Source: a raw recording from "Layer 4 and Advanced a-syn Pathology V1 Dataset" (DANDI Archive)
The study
Alpha-synuclein preformed fibrils, which seed Lewy-like aggregates, were injected into mouse primary visual cortex (V1), and neuronal calcium was imaged there in vivo, in layer 4 at 3-6 months after injection and in another mouse line at an advanced stage.

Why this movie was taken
It is one of many runs collected to follow V1 activity over months; it was not chosen for what it shows and may be uneventful. Live Scnn1a-Cre:GCaMP8s mouse 1844, 3 months after injection; the file does not say whether it got fibrils or was a control. Two-photon imaging of GCaMP8s, targeted mainly to layer 4 excitatory neurons, brighter when they fire; aggregates are not labelled. The run is labelled DG, read as drifting gratings; stimulus times are not stored. Left: fluorescence, fixed contrast. Right: same field, dF/F against each pixel's 30th percentile in this clip, 0% (black) to +77% (white); fine speckle is noise, embossed edges are tissue motion. Excerpt of 600 of 1500 raw frames at 10 Hz, 4 averaged per frame (0.4 s), 0-59.6 s; rigidly aligned and smoothed; bleaching not corrected. Scale not recorded; the picture may be rotated or mirrored.

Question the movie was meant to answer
Which labelled cells, if any, change in brightness during the run, when, and separately or together?

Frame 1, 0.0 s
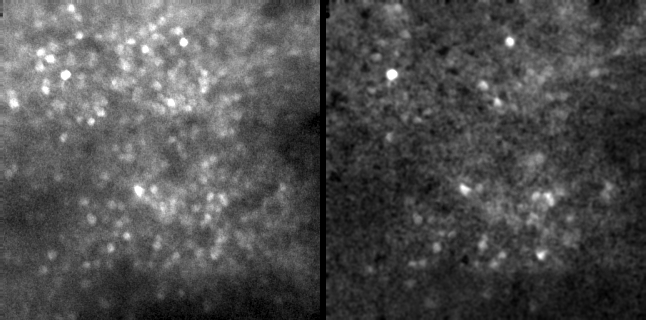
Layer 4 excitatory neurons of mouse V1 are the system here: small, densely packed cells that receive thalamic input carrying the retinal image and pass it on, largely to layer 2/3. When one fires, calcium enters through voltage-gated channels and binds GCaMP8s, so its cell body brightens within tens of milliseconds and fades over several hundred; each 0.4 s frame therefore blends several spikes or a short burst. Drifting gratings, if that is what DG means, should drive differently tuned cells at different times. The wider study asks whether seeded alpha-synuclein pathology alters such activity, but this animal's treatment is unknown.

At the start, activity is sparse and scattered. Dozens of labelled somata are visible, yet only about ten stand clearly above their own baseline: two strongly in the upper, densely labelled group, a few weaker ones nearby, and a looser set in the lower group, including some adjacent cells. Many neurons that are bright in raw fluorescence are near baseline in dF/F, so their brightness probably reflects indicator level or resting calcium rather than firing now. The diffuse glow between somata is probably neuropil and out-of-focus cells. One frame cannot show whether the active cells are rising or decaying, or whether a stimulus drives them.

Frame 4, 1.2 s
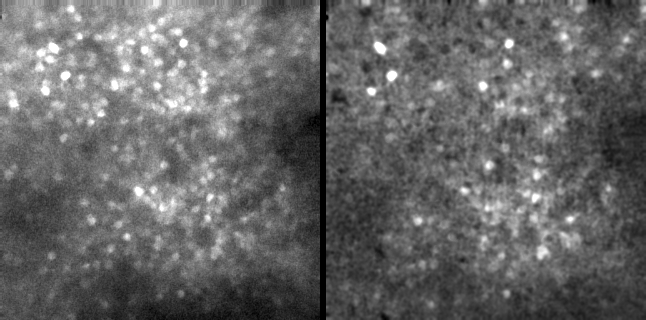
A new group of layer 4 neurons is recruited while the earlier activity partly turns over. Near the persistently bright cell in the upper group, an elongated spot (one soma or two touching) and a separate soma are dim at first, begin rising together at 0.8 s and are strong by 1.2 s. That fast rise fits bursts of spikes loading GCaMP8s with calcium. Other somata join by 1.2 s, including several in the lower group, while some of the initially active cells there and in the upper group fade. The two strongest starters stay bright, longer than a single spike's transient should last, so they are probably still firing.

The tissue between somata also brightens across the field at 1.2 s, by roughly a tenth, and most in absolute terms where labelling is dense. Shared input activating dendrites and axons, perhaps a grating onset or an arousal change, could raise neuropil and recruit cells together. Tissue movement in this frame is too slight to lift the whole field.

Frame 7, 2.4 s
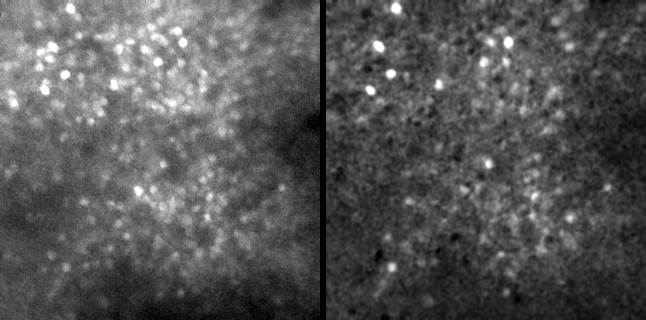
Layer 4 neurons keep handing activity from cell to cell rather than firing as one block. In the upper group, a soma near the field's edge begins rising at 1.6 s and is strong by 2.0 s, while another peaks at 1.6 s and then weakens. A third is clear only at 2.4 s. A lone neuron far below the lower group starts rising at 1.6 s and is strong by 2.0 s, and one between the groups peaks around 1.6-2.0 s, then eases. Several lower-group cells active at 1.2 s have faded, as calcium clearance after a short burst would predict. The elongated spot and its two nearby active somata stay bright, so they are probably still firing.

The neuropil glow subsides by 2.4 s even as new somata light up, so these onsets are not a field-wide brightness change. A brief shared input followed by differently tuned cells' responses could explain this, but stimulus timing is unknown.

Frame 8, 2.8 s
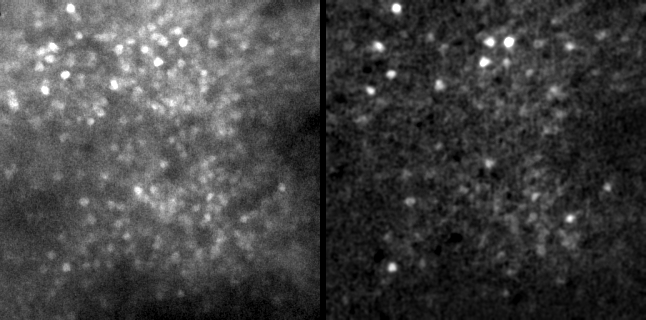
Layer 4's active cells stay strong while the glow around them sinks, and a second local set in the upper group surges. The elongated spot and its two nearby active somata, bright since about 1.2 s or earlier, still stand out from their surroundings as much as before. Their apparent dimming comes mainly from the falling neuropil signal overlying them, so they are probably still firing. On the other side of the group, two somata that were moderately bright at 2.4 s keep climbing to become strong, next to a neighbour that stays bright. A lower-group soma also strengthens, while the cell between the groups eases. The soma near the field's edge and the lone neuron far below stay bright.

The neuropil drops again across most of the field. Shared input is probably waning while a few cells are driven strongly, perhaps by a changing grating phase or orientation, or by ongoing local activity; without stimulus times these cannot be separated.

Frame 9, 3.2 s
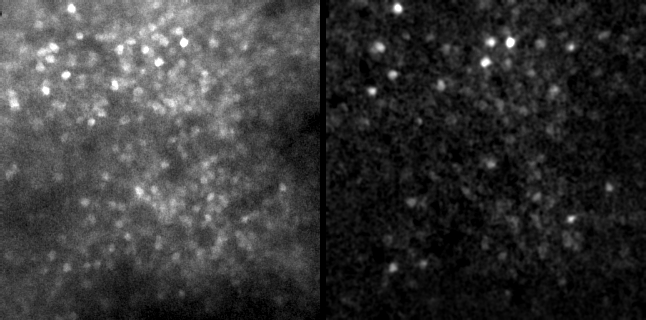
Layer 4 activity is contracting: firing probably slows in many neurons while a small subset stays strongly active. In the upper group, all three clustered somata that dominated at 2.8 s, and the soma near the field's edge, remain bright. Most of the elongated spot's local set now begins to fade, and the cell between the groups stays weak. The lone neuron far below, bright since 2.0 s, now dims too. These gradual declines fit GCaMP8s losing calcium as spiking slows. A weak soma appears beside that lone neuron, but one frame cannot establish it as a response.

The neuropil falls further, so shared input is probably still receding, while sustained drive or recent bursts could keep the brightest cells high. The neighbouring cells differ too clearly for one field-wide change to explain them. This could follow the end of a grating or a spontaneous lull; without stimulus times, neither can be chosen.

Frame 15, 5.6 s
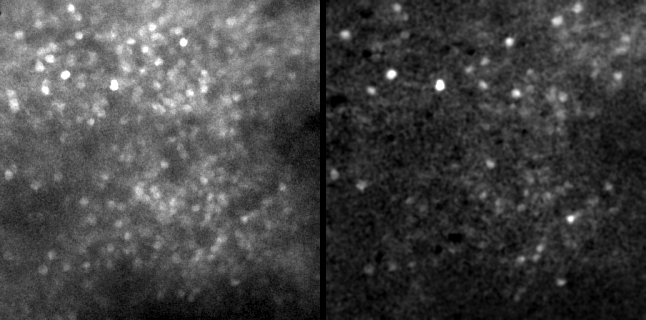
Layer 4 passes through a brief lull and then recruits a different set of neurons. The neuropil reaches its lowest point at 3.6 s and recovers from 4.0 s. One soma from the elongated spot's earlier set begins rising again at 3.6 s and stays strong from 4.0 to about 4.8 s. A nearby soma stays moderate until 4.8 s, then jumps within one 0.4 s frame and remains bright, as renewed burst firing would produce. Two of the earlier trio fade over about a second while the third stays active. The lone neuron far below, fading since 3.2 s, briefly brightens again at 4.0-4.8 s and then decays, probably a second burst. One lower-group cell stays bright throughout, so the turnover is selective.

By 5.2-5.6 s, scattered somata and neuropil brighten together on the far side of the upper group, probably from renewed shared input. A new grating, arousal or spontaneous activity all remain possible.

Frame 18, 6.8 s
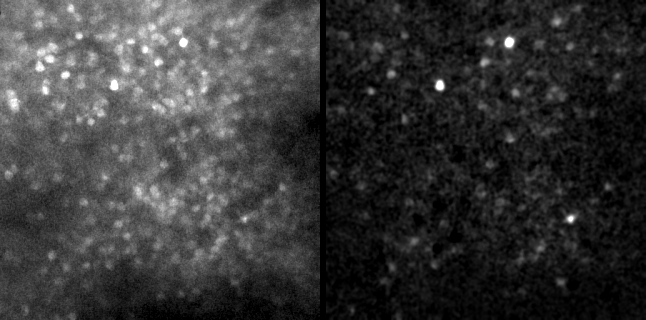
Layer 4 loses most of its renewed activity within about a second, while one neuron moves against that trend. Neuropil between the somata is still raised at 6.0 s, especially around the lower group, then falls through 6.4 and 6.8 s, so the shared input suggested at 5.2-5.6 s was probably brief. Many upper-group somata dim with it, including several on the far side. Others fade at their own pace, as expected when spiking slows and calcium is cleared.

One upper-group soma, already moderately bright at 5.6 s, climbs steadily to become one of the brightest by 6.8 s. Calcium rising over three frames suggests continued or repeated bursts rather than one spike. A weaker neighbour also strengthens by 6.4 s. The brightest upper-group cell and the persistent lower-group cell stay high, so they are probably still firing. Falling neuropil cannot explain that selective rise; tuned visual drive or local recurrent activity could, but without stimulus times neither can be chosen.

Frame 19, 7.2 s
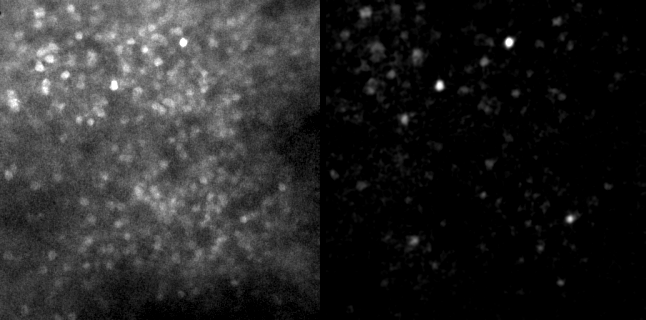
Layer 4 sinks deeper into the lull while its three brightest neurons hold on. The two leading upper-group somata remain far above baseline, and the persistent lower-group cell is still clear though somewhat dimmer, so all three are probably still firing or carrying calcium from recent bursts. The neuropil between somata drops sharply within one 0.4 s frame, and several weakly active somata fade with it. The drop is two to three times larger in bright, densely labelled tissue than in the darkest tissue, as waning shared input would produce by lowering dendritic and axonal calcium.

Against that fall, a few neurons on the densely labelled side brighten together. One soma near the field's corner rises from baseline within this frame, and another at the upper group's lower edge, already rising at 6.8 s, is now strong. One near the lower group strengthens too. The pattern of somata elsewhere stays as sharp as before, so these are probably newly driven cells, perhaps ones preferring a different phase of the stimulus, rather than a focus shift.

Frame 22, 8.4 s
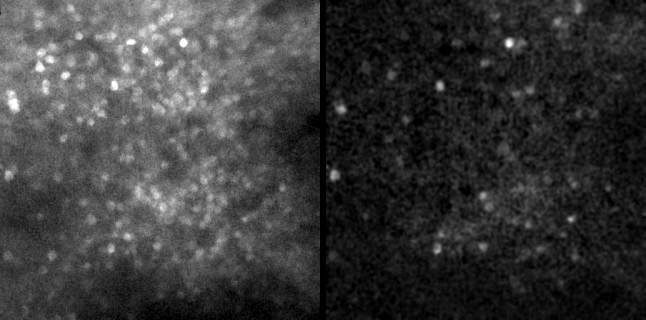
Layer 4 ends its lull, first through single neurons and then through a field-wide rise. At 7.6 s, one lower-group soma jumps from faint to bright within 0.4 s, then decays through 8.4 s, as a short burst followed by calcium clearance would produce. Another soma farther down that group starts dimly at 7.6 s, strengthens by 8.0 s and then eases. These neurons switch on while the neuropil is still near its floor, so a few cells can be driven without strong shared input. The corner soma that rose at 7.2 s fades over the next 0.8 s, also like a brief burst. The two leading upper-group cells and the persistent lower-group cell decline slowly.

At 8.4 s the neuropil rises abruptly, most visibly around the lower group, and several somata near the field's edges and in the lower group brighten, two of them already rising at 8.0 s. Renewed shared input is likely. The neuropil had also lifted off a floor at 4.0 s, so the two recoveries are about four seconds apart, which may reflect a repeating stimulus.

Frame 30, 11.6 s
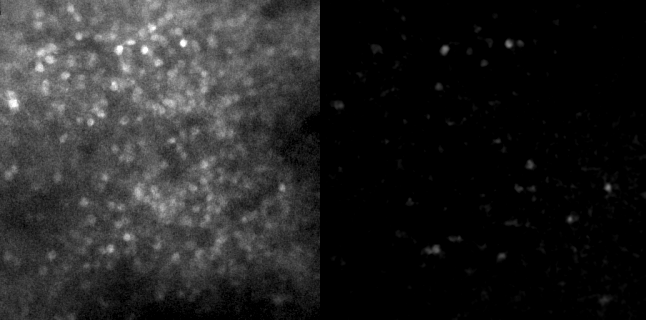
Layer 4 activity passes through another shared rise, shifts to new neurons, and then drops back again. Neuropil brightens further at 8.8 s, especially around the lower group, where several somata join, then subsides by 10.0 s. A soma at the field's edge peaks at 8.8 s and fades by 10.0 s, like a burst followed by calcium clearance. The leading upper-group cell stays bright while its former partner declines. In the lower group, one soma brightens at 10.0 s, and by 10.4 s a neighbour that had faded joins it again.

At 10.8-11.2 s an upper-group soma that had been below its own baseline becomes strongly bright, and another between the groups brightens, so both probably began bursting.

At 11.6 s the background falls within 0.4 s to a third trough, after those at 3.6 and 7.2-8.0 s, so troughs now recur about every four seconds. The fall is several times larger in bright tissue than in dark tissue and somata stay sharp, so stray light or refocusing fits poorly. Neuropil losing a rhythmic shared drive, probably a repeating grating cycle, fits better.

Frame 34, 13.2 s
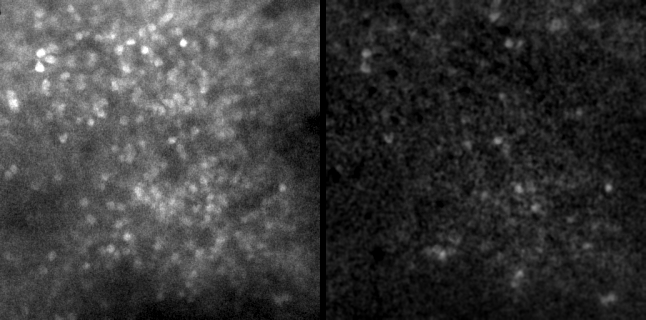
Layer 4 neurons recruit one another's neighbours in sequence while the background recovers more slowly. In the upper group, a soma near the field's edge starts rising at 12.0 s, before the background does, and is strong by 12.4 s. A second soma just beside it joins clearly by 12.8 s, and both ease by 13.2 s, like short bursts followed by calcium clearance. A lower-group soma jumps at 12.0 s, peaks around 12.4 s and then weakens. A neuron between the groups rises at 12.4-12.8 s, and two more in the lower group stand out by 13.2 s. The upper-group cell that had stayed bright is much weaker by 12.4 s, so its firing probably slowed.

The background climbs over about 1.2 s, the third such recovery at roughly four-second spacing. Neuropil driven by a recurring shared input is the likeliest cause, since the somata stay equally sharp throughout. That input does not fix when each cell fires, because cells rise and fade out of step with it. Stimulus times would be needed to tell tuned visual responses from spontaneous activity.

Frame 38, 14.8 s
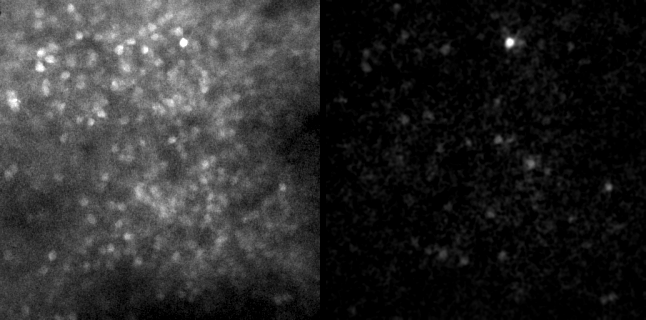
Layer 4 activity narrows again, and one upper-group neuron becomes the strongest responder while most others quieten. Its soma, modestly bright at 13.2 s, climbs from 14.0 s through 14.4 s to far above baseline at 14.8 s, including in raw fluorescence. A rise over several frames suggests repeated or intensifying bursts adding calcium faster than it is cleared. A neighbour just beside it stays much weaker, so the drive is cell-specific.

Two lower-group somata clear at 13.2 s fade by 14.0 s, and the adjacent pair near the upper group's edge dims more slowly, both fitting slower firing. Between the groups, a persistent soma is briefly joined by a neighbour at 14.4 s, while another cell begins rising then and strengthens by 14.8 s.

The background peaks at 13.6 s and then falls for over a second, close to when the four-second rhythm predicts another trough. Waning shared input probably explains this, and it makes the single strong responder stand out as driven separately.

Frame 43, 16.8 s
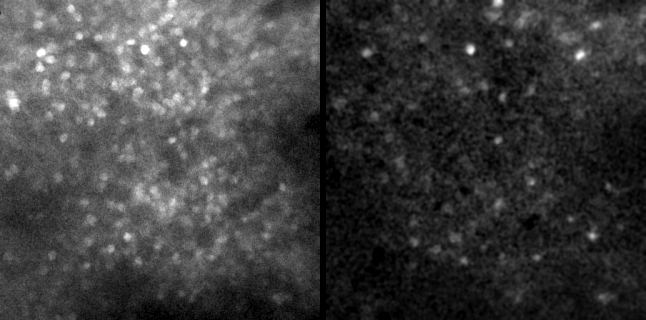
Layer 4 neurons take turns as the leading responder, each for about a second. The upper-group soma that dominated at 14.8 s holds through 15.2 s, then fades to about its modest earlier level by 16.8 s, as expected when bursting stops and GCaMP8s loses calcium. A second upper-group cell starts at 15.2 s, is strong at 15.6-16.0 s and then declines. The upper-group soma that had flared at 11.2 s flares again at 15.2 s, four seconds later. Another, on the group's densely labelled side, jumps at 15.6 s and eases. A further cell climbs from 16.0 s to its peak at 16.4 s, and by 16.8 s a dimly labelled neuron in sparser tissue and one at the field's edge flare. Such staggered onsets fit cell-specific drive rather than one synchronous volley.

The persistent soma between the groups strengthens until 16.4 s, then eases, while its neighbour fades earlier. Several lower-group cells respond weakly around 15.6-16.0 s.

The background climbs gradually from a shallow minimum around 14.8-15.6 s, so shared input is probably rising again on the four-second rhythm. The repeat flare also fits a recurring stimulus.

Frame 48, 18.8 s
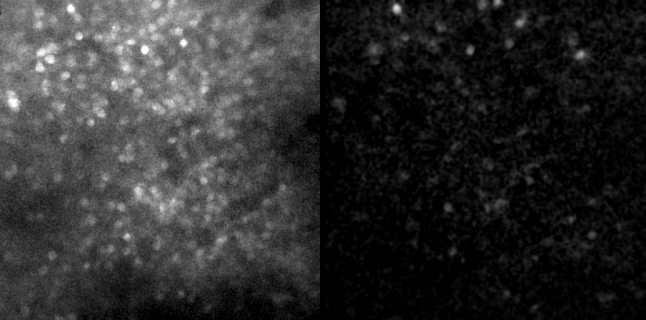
Layer 4 runs through a short series of individual bursts and then falls quiet, with one neuron rising against the decline. Near the upper group's sparse side, a soma jumps at 17.2 s, is strongest around 17.6-18.0 s and fades over the next second. The dimly labelled neuron that flared at 16.8 s holds until about 18.0 s, then also decays. An adjacent pair within the upper group joins at 17.2-17.6 s, along with a lone cell below that group, and all are fading by 18.4 s. Brief bursts followed by calcium clearance fit these time courses. A soma between the groups is lost by 17.6 s, whereas a lower-group cell lasts until 18.4 s, so firing does not stop everywhere at once.

An upper-group soma at the field's edge, weakly active from 17.2 s, strengthens at 18.4 s and leads by 18.8 s, probably through renewed bursting. The background falls from 17.2 s, even in sparse tissue, as in the earlier four-second cycles. Waning shared input probably contributes, but it cannot explain this selective rise.

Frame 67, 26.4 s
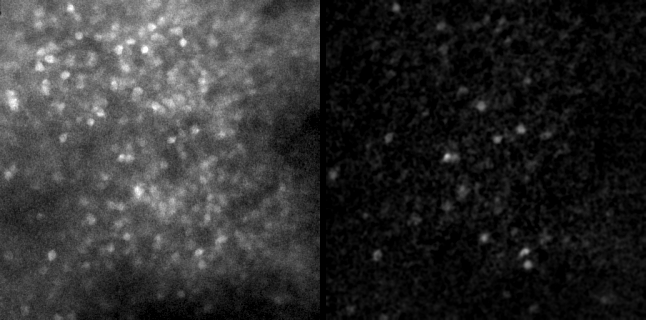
Layer 4 activity shifts from the upper group to neurons between and within the lower group, and some of these cells fire repeatedly. The upper-group leader of 18.8 s fades by 20.0 s, when the corner soma that had flared at 7.2 s jumps to become the strongest responder, then decays over about 2 s. By 21.2 s an adjacent pair between the groups is active. It stays active through 26.4 s, far longer than one transient, so spiking probably continues, with the brighter partner changing.

One lower-group soma is strong at 21.2 s, nearly lost by 23.6 s and strong again at 25.2 s, four seconds on, which fits separate bursts. A lone neuron beside that group builds to a peak around 24.0 s, when the upper-group soma seen at 11.2 and 15.2 s also flares, then decays. By 26.4 s two neighbouring lower-group somata have brightened together, perhaps through shared input.

The background bottoms out near 20.0 and 23.6 s, continuing the rhythm of about four seconds, while somata stay sharp. Recurring visual drive therefore explains both the dips and the re-firing better than focus changes or chance.

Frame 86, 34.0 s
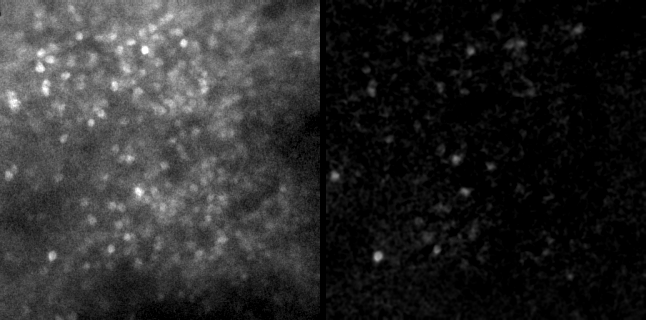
Layer 4 keeps rotating activity among small sets of neurons, and several cells fire in separate episodes. The corner soma flares at 28.0-28.4 s, as it did at 20.0 s. An adjacent pair at the field's edge is strongly bright together at 28.8 s and weak by 30.4 s, yet only one member flares again at 32.8 s. The two probably share some input but are not locked together. A lone neuron beside the lower group is strong at 28.4, 30.0-30.4 and 34.0 s and nearly lost by 32.8 s, which fits separate bursts with calcium clearance between them.

The persistent pair between the groups shifts to its other partner, which peaks around 30.0 s and eases slowly. A lower-group soma rises at 31.2 s and leads at 31.6 s as two upper-group somata flare, one of them the cell that also flared at 27.2 s. From 32.4 s two other lower-group cells join the leader, which stays bright past 33 s.

The background bottoms out at 28.0 and 31.6 s, about four seconds apart again. Repeated tuned drive is the likeliest reason for the re-firing, although weak responses may be hidden at the troughs.

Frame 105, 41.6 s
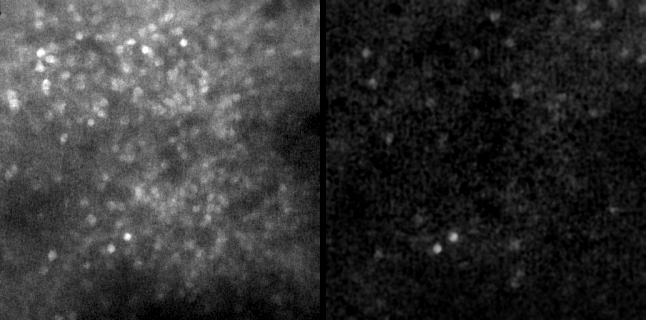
Layer 4 concentrates its activity in the lower group, where successive small sets of neurons take over from one another. The neuropil first sinks to a long trough at 35.6-36.4 s, during which a field-edge cell stays bright and the corner soma and the lone neuron beside the lower group switch on. The lone neuron is strongest at 36.8 s, is lost by 39.2 s, fires again at 40.4 s and fades, about four seconds after its previous burst. A lower-group soma is strongly bright at 37.2-37.6 s with a weaker neighbour, but is weak by 39.2 s, when an adjacent pair elsewhere in the group leads. That pair fades by 40.4 s, and two other neighbouring somata are bright together, staying so at 41.6 s. Brief bursts followed by calcium clearance fit the first sets; the last pair probably keeps firing and may share input.

The troughs at 35.6-36.4 and 39.6 s keep roughly to the four-second rhythm and the somata remain sharp, so withdrawal of shared drive explains them better than a loss of focus. Cells that fire at the troughs are probably driven by a different phase of the cycle, perhaps grating onset or offset.

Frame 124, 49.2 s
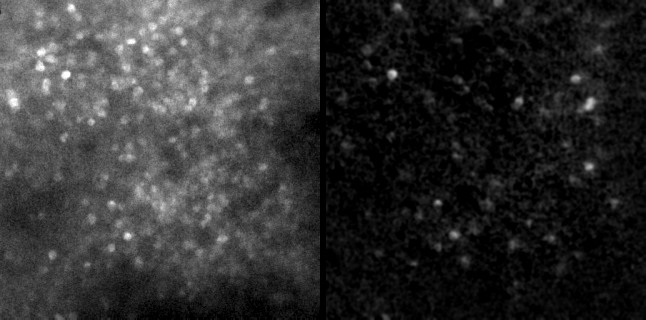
Layer 4 fires a second joint burst in the lower group, then, by 49.2 s, recruits a set of neurons on the sparse side of the upper group. The lower-group pair stays active through 42.8 s, eases, and surges again in both members at 44.4-44.8 s together with the lone neuron beside it, four seconds after these cells last rose together. Such repetition fits a returning shared input. The pair then decays at different rates, so by 45.6 s one member is clearly stronger. An upper-group soma, faint at 44.0 s, rises from 44.8 s to become the strongest responder by 45.6 s, with a weaker cell below it. It dims by 46.8 s and is bright again at 49.2 s, perhaps through a second burst.

The neuropil sinks to another long trough at 46.8-48.0 s without any loss of soma sharpness, so shared drive probably lapses then. As it recovers, one sparse-side soma switches on at 48.4 s and others join by 48.8-49.2 s, along with the neuropil around them. They probably receive common visual drive, though a spontaneous local event could do the same.

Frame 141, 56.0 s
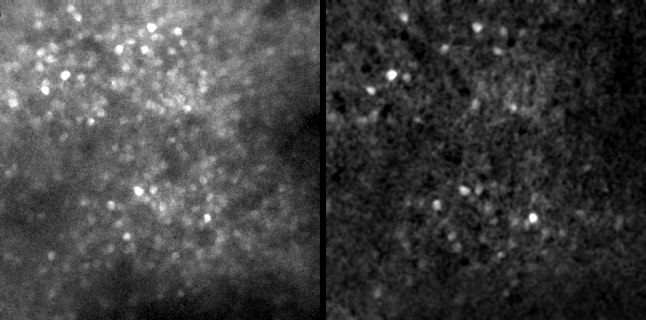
Layer 4 activity leaves the sparse-side neurons and settles in the lower group, until several upper-group cells rejoin by 56.0 s. The sparse-side somata fade by 51.6 s, consistent with brief bursts followed by calcium clearance. A cell between the groups flares at 50.8 s, dips, peaks again at 53.2 s and then decays. In the lower group, one of two touching somata is active around 51.6-52.0 s and eases, and the other takes over from 53.2 s, strengthening to become one of the brightest cells, probably through continued spiking. A nearby neuron peaks at 53.6 s and is lost by 56.0 s. Another lower-group soma stands out at 51.6 s, weakens, then flares again.

The upper-group soma that was bright at 49.2 s is quiet by 52.8 s, returns at 55.6 s and is strongly active at 56.0 s, fitting another burst. The background dips at 51.6 and again at 54.0 s, then climbs through 56.0 s without a trough near 55.6 s, so the four-second rhythm is less regular here. Dark patches beside some somata at 56.0 s suggest tissue motion, which makes the weaker upper-group responses uncertain.

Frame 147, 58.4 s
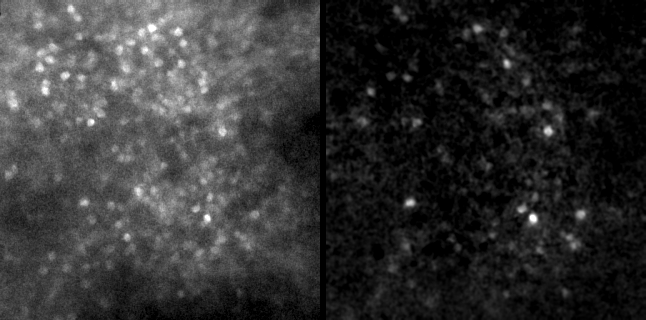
Layer 4 hands activity to new neurons, then recruits several near and within the lower group as the background falls. The upper-group soma that led at 56.0 s dims from 56.8 s and is nearly lost by 58.0 s, while a pair at the field's edge peaks at 56.4-56.8 s and fades, both fitting calcium clearance after bursts. A neuron on the lower group's outer side starts at 57.2 s, peaks around 57.6-58.0 s and eases. An upper-group soma rises with it but holds longer, so any shared drive does not fix how long each cell fires.

The brightest lower-group cell holds until 56.8 s, declines to a partial minimum at 57.6 s, then returns strongly within one 0.4 s frame at 58.4 s, probably through a fresh burst. Two nearby somata stand out then, as does one between the groups that was already rising at 57.6-58.0 s. Tissue motion or a small focus change may distort faint cells here, because somata match their usual pattern less well, but it would not produce these selective rises. Common visual drive or a spontaneous event could.

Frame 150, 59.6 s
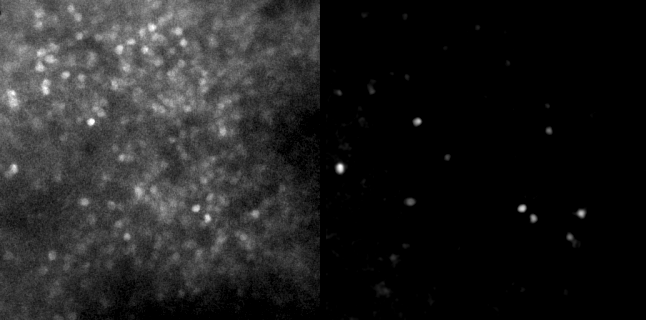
Layer 4 completes the lower-group recruitment begun at 58.4 s, then activates two neurons elsewhere as the clip ends. The weaker neighbour of the brightest lower-group cell surges at 58.8 s and overtakes it by 59.2 s, while two outer lower-group somata strengthen, so these cells probably share some input. A neuron between the groups flares briefly at 58.8 s. At 59.2 s an upper-group soma jumps within one 0.4 s frame, and a soma at the field's edge, already rising at 58.8 s, becomes the strongest responder, as fresh bursts would produce.

The background falls at 59.2 s and further by 59.6 s, where the four-second rhythm predicts a trough. Shared input is probably waning again, and because somata sit on that glow, their common dimming at 59.6 s need not mean firing stopped.

Across the minute, neurons fired in staggered, recurring episodes, with small sets overlapping and no whole-population volley, while the neuropil waxed and waned about every four seconds. A repeating grating cycle probably sets that beat. Which grating each cell prefers, and any effect of pathology, cannot be judged without stimulus times and treatment.

